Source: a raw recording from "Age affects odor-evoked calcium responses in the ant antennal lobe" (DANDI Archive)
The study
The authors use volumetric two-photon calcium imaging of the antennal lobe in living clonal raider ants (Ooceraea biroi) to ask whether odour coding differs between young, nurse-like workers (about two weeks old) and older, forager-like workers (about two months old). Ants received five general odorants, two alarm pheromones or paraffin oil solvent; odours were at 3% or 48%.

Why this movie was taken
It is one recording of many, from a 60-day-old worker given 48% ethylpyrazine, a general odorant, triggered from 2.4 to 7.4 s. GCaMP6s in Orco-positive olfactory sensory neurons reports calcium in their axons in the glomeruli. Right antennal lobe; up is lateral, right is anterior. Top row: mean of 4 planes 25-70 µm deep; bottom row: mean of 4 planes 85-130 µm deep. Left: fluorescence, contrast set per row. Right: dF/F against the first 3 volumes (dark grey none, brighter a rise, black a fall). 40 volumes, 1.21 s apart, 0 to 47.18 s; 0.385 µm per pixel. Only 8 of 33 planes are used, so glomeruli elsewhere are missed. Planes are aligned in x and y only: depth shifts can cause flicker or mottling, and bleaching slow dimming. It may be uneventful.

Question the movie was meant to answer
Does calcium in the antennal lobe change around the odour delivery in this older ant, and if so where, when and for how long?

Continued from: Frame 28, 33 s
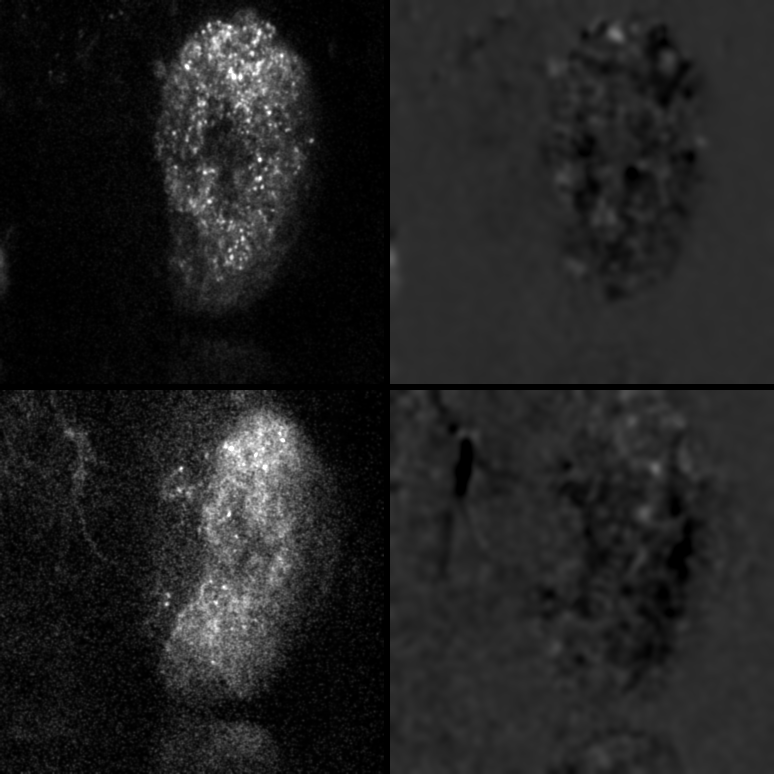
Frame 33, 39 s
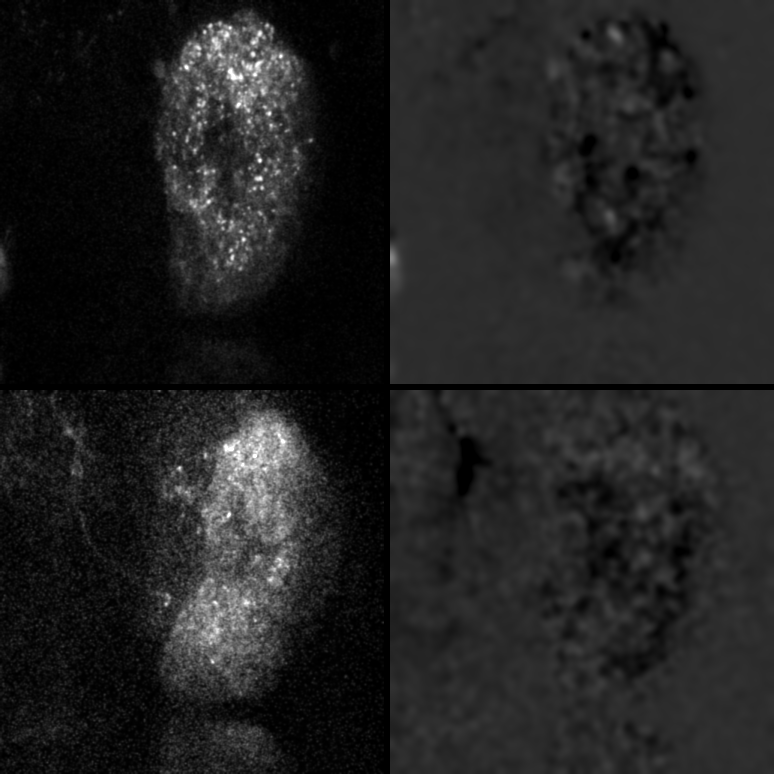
The two groups of sensory terminals that brightened after the odour command now lose signal together, 27 to 31 s after it ended. The shallow lateral tip eases from about 30% to 24% above baseline by 39 s. The deep anterior-lateral spot weakens from 35 s and is only about 11% up by 38 to 39 s. A slow shared decline fits calcium being cleared from a few terminals after a weak, long-lasting input, although gradual tissue drift or bleaching could contribute. The spot medial to them fails to last, and none of these sites became a filled glomerulus. The smoother anterior-lateral patch, nearly lost at 31 s, is back at 34 s and then fluctuates around 6 to 10%.

The brain makes smaller shifts around its displaced position. The deep anterior dark band breaks into changing patches, and the line along the medial mass's border returns faintly at 34 s and then goes. The posterior fibre keeps its strong dF/F loss.

In the shallower neuropil, several compact dark spots hold their places from 36 to 39 s. Bright terminals displaced from the sampled depth probably explain these losses, though slowly falling calcium in some terminals cannot be excluded.

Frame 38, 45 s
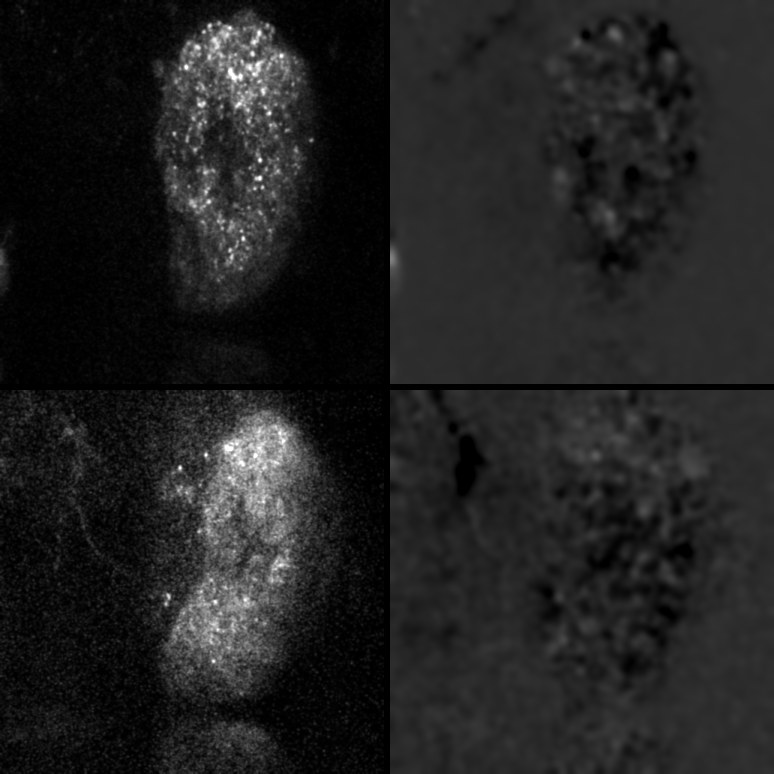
Signal in the candidate odour-driven terminals is now low but not gone 32 to 37 s after the command ended. The shallow lateral tip stays near 21 to 25% above baseline, about half its earlier peak. The deep anterior-lateral spot briefly regains about 22% at 41 s and then falls back to around 15%. That unevenness shows that movement still modulates the spot, even if calcium started it.

The larger, smooth patch beside it stays visible and fluctuates between about 9 and 14%, looking filled at 41 s and again at 44 and 45 s. Its glomerulus-like shape recurs, so weak spontaneous input to one glomerulus is possible. Its timing rules out a simple odour response, and a glomerulus moving through the sampled depth would look similar.

Displacement remains likely for the patch because by 45 s the deep lateral neuropil is slightly brighter while the central and anterior neuropil is darker, as a tilt could produce. Two posterior fibre strands are visible again, with a thin light line trailing from the dF/F loss, and a diagonal loss outside the shallow neuropil deepens. The compact dark spots in the shallower terminals largely hold their places, suggesting a lasting offset.

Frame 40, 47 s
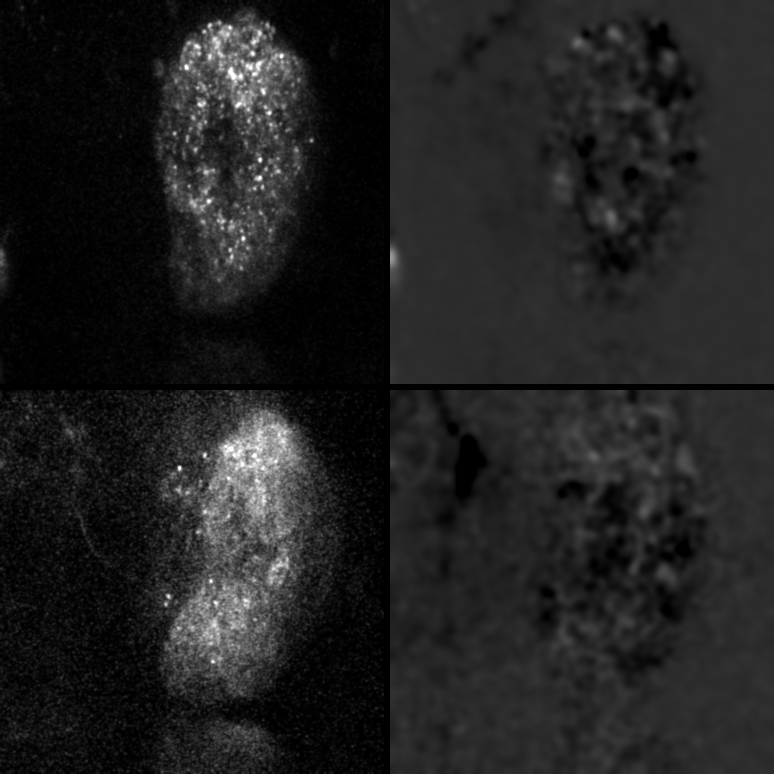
The recording ends with a small remnant of the signal that followed ethylpyrazine, 39 to 40 s after the command ended. The shallow lateral tip is still about 21% above baseline and the deep anterior-lateral spot about 17%, each roughly half its peak or less. Lobe-wide fluorescence is instead 6 to 7% below baseline, probably through displacement and some bleaching. The smooth deep anterior-lateral patch narrows to a wedge by 47 s, so weak spontaneous input there stays possible but unproven. A small rise reappears at the anterior edge between the deep masses, where brief rises came at 11 and 16 s. A ring-like profile sharpens there too, so structure moving through the sampled depth explains it better than calcium entry. Meanwhile one posterior fibre strand fades, and the light line trailing from its dF/F loss gives way to a dark one.

The shallower terminals keep their dark spots, with slightly more loss at the medial end, fitting a lasting offset.

Ethylpyrazine may therefore have driven only a few terminals in these planes, slowly and weakly, or none if both sites are displacement. Unsampled glomeruli, averaging across depths or failed delivery could also hide a response. One trial cannot show that age reduced sensitivity.

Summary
Orco-positive sensory neurons carry odour signals from the antenna into antennal-lobe glomeruli, where spikes admit calcium and trigger transmitter release. GCaMP6s thus reports sensory input, rather than lobe output. At 0 s the terminals fill a punctate neuropil around a dim core. From 2.4 to 7.4 s, during the ethylpyrazine command, no glomerulus shows a convincing rise. Just afterwards, two small sites brighten. A spot about 5 µm across at the shallow lateral tip climbs from 8 s, peaks near 44% above baseline at 16 to 17 s and is still about 21% up at 47 s. A similar deep anterior-lateral spot starts near 10 s and follows almost the same time course. A larger deep anterior-lateral patch appears only at 23 to 25 s, nearly vanishes at 31 s and then recurs weakly.

Meanwhile the brain appears to shift repeatedly. A fibre posterior to the lobe loses signal, nearly returns to baseline at 28 to 29 s and leaves again, and lobe-wide fluorescence partly follows it while drifting 6 to 7% down. The punctate terminals otherwise largely keep their pattern.

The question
In the sampled planes there is no strong or broad response during the command, but there may be a weak, slow and very local one: two sites that start 1 to 3 s after the command ends, plateau for about 20 s and decline. Their gradual course, the steady puncta around them and their persistence at 28 s favour calcium. Against it, they are small and do not rise clearly in a second ethylpyrazine recording of this ant, where the tip was already bright, so a bright structure entering the sampled depth could explain them. The late timing does not exclude an odour response: in the same ant an alarm pheromone raises one deep anterior glomerulus from about 6 s for over 20 s, and another 60-day-old ant answers ethylpyrazine from about 5 s with a very strong deep glomerular rise lasting to the end. The movie therefore answers the question partly. The main evidence is the contrast between 7 s, when nothing stands out, and 11 to 19 s, when both spots do. Most planes are absent and odour arrival is not confirmed. This trial cannot show that age reduced sensitivity, and the strongly responding older ant argues against a general loss.

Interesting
First, the lateral-tip and deep anterior-lateral spots rise and fall together although they lie at different depths. They could be terminals of weakly driven receptor neurons; confidence is moderate. Tracking both in all planes with a calcium-insensitive marker, across repeated odour, solvent and no-odour trials, would separate calcium from displacement.

Second, compact losses persist in the shallower terminals: one at the anterior edge is already faint at 0 s, and others are clear by 19 s and remain at 47 s. They could mean falling basal calcium in a few terminals, but displacement is more likely. Following individual puncta in three dimensions, then silencing antennal input, would test this.

Third, labelled puncta lie just posterior to the deep neuropil, with a curved fibre passing nearby. They might be a small sensory tract or outlying terminals, but the fibre could be tracheal or autofluorescent. Their presence is fairly certain, their identity is not. Imaging unlabelled ants, then antibody staining and tracing in labelled brains, would resolve it.

